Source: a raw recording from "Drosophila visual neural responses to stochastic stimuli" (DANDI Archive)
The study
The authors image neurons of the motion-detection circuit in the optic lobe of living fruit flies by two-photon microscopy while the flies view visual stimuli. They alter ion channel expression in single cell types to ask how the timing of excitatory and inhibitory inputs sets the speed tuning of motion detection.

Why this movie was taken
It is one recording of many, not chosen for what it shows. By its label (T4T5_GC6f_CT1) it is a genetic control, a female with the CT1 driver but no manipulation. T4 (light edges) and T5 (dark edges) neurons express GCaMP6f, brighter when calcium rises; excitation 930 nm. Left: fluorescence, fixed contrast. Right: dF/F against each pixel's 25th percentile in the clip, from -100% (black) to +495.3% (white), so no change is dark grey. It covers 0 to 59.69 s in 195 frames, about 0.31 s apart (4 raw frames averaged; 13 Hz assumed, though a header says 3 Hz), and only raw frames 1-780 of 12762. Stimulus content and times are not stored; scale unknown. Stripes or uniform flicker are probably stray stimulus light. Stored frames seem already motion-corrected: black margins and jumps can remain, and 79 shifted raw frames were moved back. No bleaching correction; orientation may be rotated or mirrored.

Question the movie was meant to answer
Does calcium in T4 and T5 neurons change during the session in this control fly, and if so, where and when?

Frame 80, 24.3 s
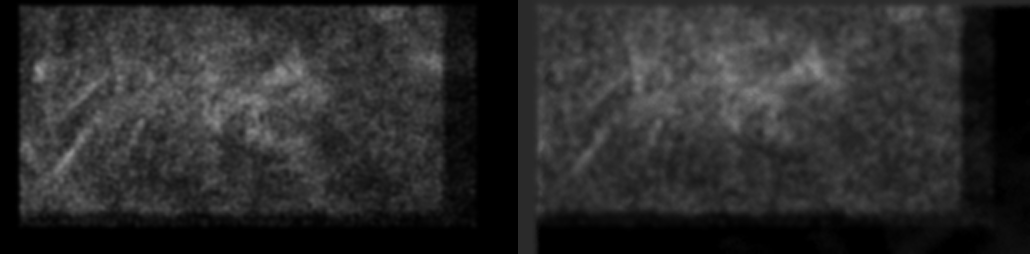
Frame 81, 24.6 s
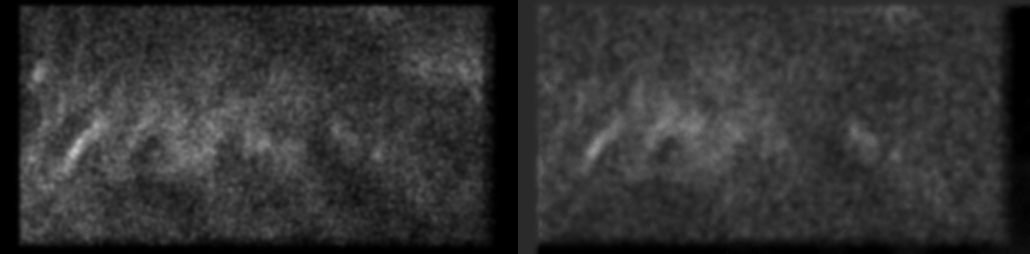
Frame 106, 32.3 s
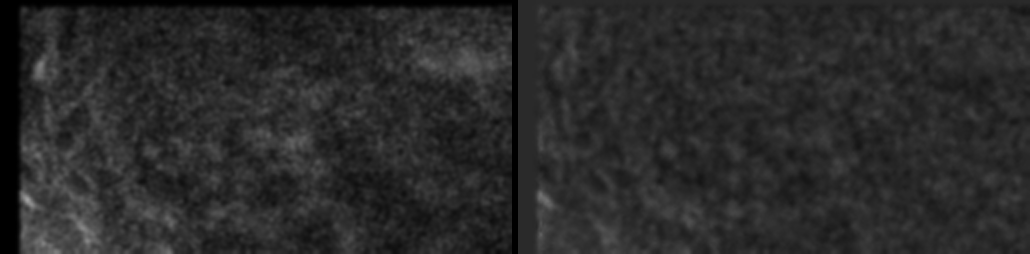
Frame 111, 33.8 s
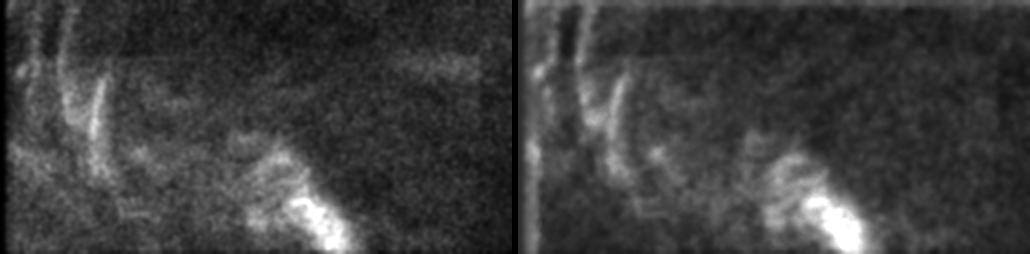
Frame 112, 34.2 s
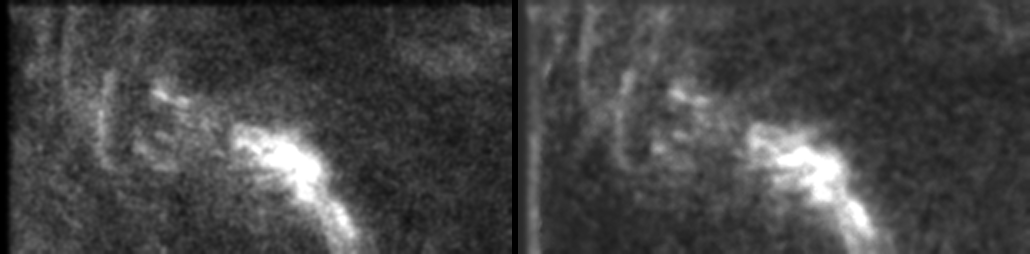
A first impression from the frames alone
Tilt of the active neurites follows light polarity, not sweep direction. Seen: in the two bands that accompany light rises, the active neurites near the edge strand run roughly parallel to that edge (12.6-13.2 s and 33.8-34.2 s). In the two bands tied to light falls they lean the other way, toward the lower near edge (23.7-24.6 s, and the forked pair at 45.8 s). Each polarity pair contains one downward and one upward sweep, so direction does not explain the difference. Known: T4 and T5 axons reach the lobula plate from different neuropils by different routes. Inference: the plane may cut two fibre populations, T4 and T5, and separate them by geometry without a stimulus log. Limits: two bands per polarity; fibres at 13.5-13.8 s and 25.5 s run obliquely in a shared third orientation; the bands are compared at different stages.

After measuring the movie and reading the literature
Light and dark edges light up differently tilted fibres
In one fly, the few thin nerve fibres that glowed when the background darkened leaned differently from those that glowed when it brightened, whichever way the activity swept, perhaps because the two motion-sensing cell types reach the same brain region by different, already described routes.

The tests that would settle cell type, a stimulus log, single-type drivers and the remaining epochs, could not be run. The tilt contrast did not repeat by measurement in the two other flies where orientation was measured. What follows is a one-fly result.

T4 answers moving light edges and T5 moving dark edges. Both project to the lobula plate, but T4 dendrites lie in the medulla and T5 dendrites in the lobula. Here both carry the same indicator.

Four calcium bands cross the field. Background brightness rises around the first and third and falls around the second and fourth, while the first two travel down and the last two up, so polarity and direction are crossed. Calling a background rise a light edge is an inference.

The first reader's observation holds. With fixed detection rules, 4 of 4 fibres in dark bands carry a '/' tilt of 37 to 48 degrees, and 0 of 13 in light bands do; 11 of those 13 lie within 20 degrees of vertical. A stricter threshold gives 4 of 4 against 0 of 11, a looser one 6 of 10 against 3 of 26. Each dark fibre has a differently tilted light fibre within 34 px. A line-filter bank agrees in three of four bands; the fourth is not above noise in its box. Lower in the field a third orientation appears in light bands, with traces in dark ones.

Could processing have made this? Shifting frames cannot rotate a fibre, and this is a single plane, not a projection. Averaging four raw frames can double or blur a moving fibre, and some fibre frames are visible composites (80, 111). But both tilts are plain in frames with little or no black margin (43 and 112 light; 77, 150, 151 dark). The excerpt matters more: 780 of 12762 raw frames leave two full bands per polarity. Small depth shifts are not excluded, although a resting bead keeps its shape in most fibre frames checked.

In rec_15982558 an edge strip brightens for light only (63 to 86 grey levels against 4 to 5) while neuropil spots answer both polarities equally. That fits T4 dendrites, with light-only fibres alongside, but is polarity selectivity and not a tilt rule. rec_15982848 shows the same V-shaped neurites for both polarities.

The best account, at about 60%, is that the plane cuts T4 and T5 neurites at different angles, as expected from electron microscopy of T4 bundles and T5 sheets (PMC6797552). The main rival is chance sampling of fanning fibres. What is left as new is small: seeing the split in live calcium signals. The source paper could not be opened.

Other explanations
1) Few-fibre sampling: neurites fan out and the bands happened to light different ones, regardless of cell type. For: 4 dark fibres, one fly, no measured repeat, a third orientation low in the field, same neurites for both polarities in rec_15982848. Against: all 4 have a differently tilted light fibre within 34 px, and both sweep directions agree. About 27%.
2) Depth or brain movement bringing other fibres into the plane. For: black margins cluster in three of the four bands; bead match only 0.44 and 0.53 in frames 43, 44. Against: bead match 0.93, 0.92, 0.78, 0.89, 0.88, 0.93 in frames 80, 81, 111, 112, 150, 151; the patch match is weaker in frames 44 and 80 (0.48, 0.40). Small depth shifts are not excluded. About 9%.
3) Direction subtypes and not polarity. Against: the crossed design. About 2%.
4) Line-scan shear, averaging streaks, noise. Against: see full report. About 2%.

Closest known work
Nearest: PMC6797552 (opened, passages), EM of the second optic chiasm. Same: T4 fibres run in medulla-lobula plate bundles, T5 fibres in lobula-lobula plate sheets interleaved with them. Differs: anatomy only, no calcium, no polarity. Left as new: only seeing a tilt split by polarity in live calcium signals of a mixed T4/T5 recording, in one fly.
PMC6338461 (opened, passages): T4 input in M10, T5 input in Lo1, both project to the lobula plate; EM.
PMC5582866 (opened, passages): calcium imaging of T4 and T5 separated by ON and OFF stimuli, recorded in the lobula plate; no fibre direction seen in the passages read.
PMC5047565 (opened, passages): T4/T5 terminals imaged for motion direction; no ON/OFF fibre separation seen in those passages.
Maisak et al. 2013, cited inside these for T4 = light and T5 = dark, was not opened.

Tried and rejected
Results against or neutral: orientation histograms in rec_15982558 and rec_15982465 do not separate the polarities clearly; the low threshold blurs the split (6 of 10 against 3 of 26); the filter bank misses dark 2 in its box, and one rest frame reaches z 10.8; rec_15982848 shows the same neurites for both polarities. Failed tools: a detector with base subtraction gave no output, and its rerun was swamped by the black left margin and is not relied on. Unregistered landmark correlation was uninformative. The light-only strip in rec_15982202 was set aside because its neuropil also hardly answers dark edges (8.6, 15.5 against 106, 47.6).

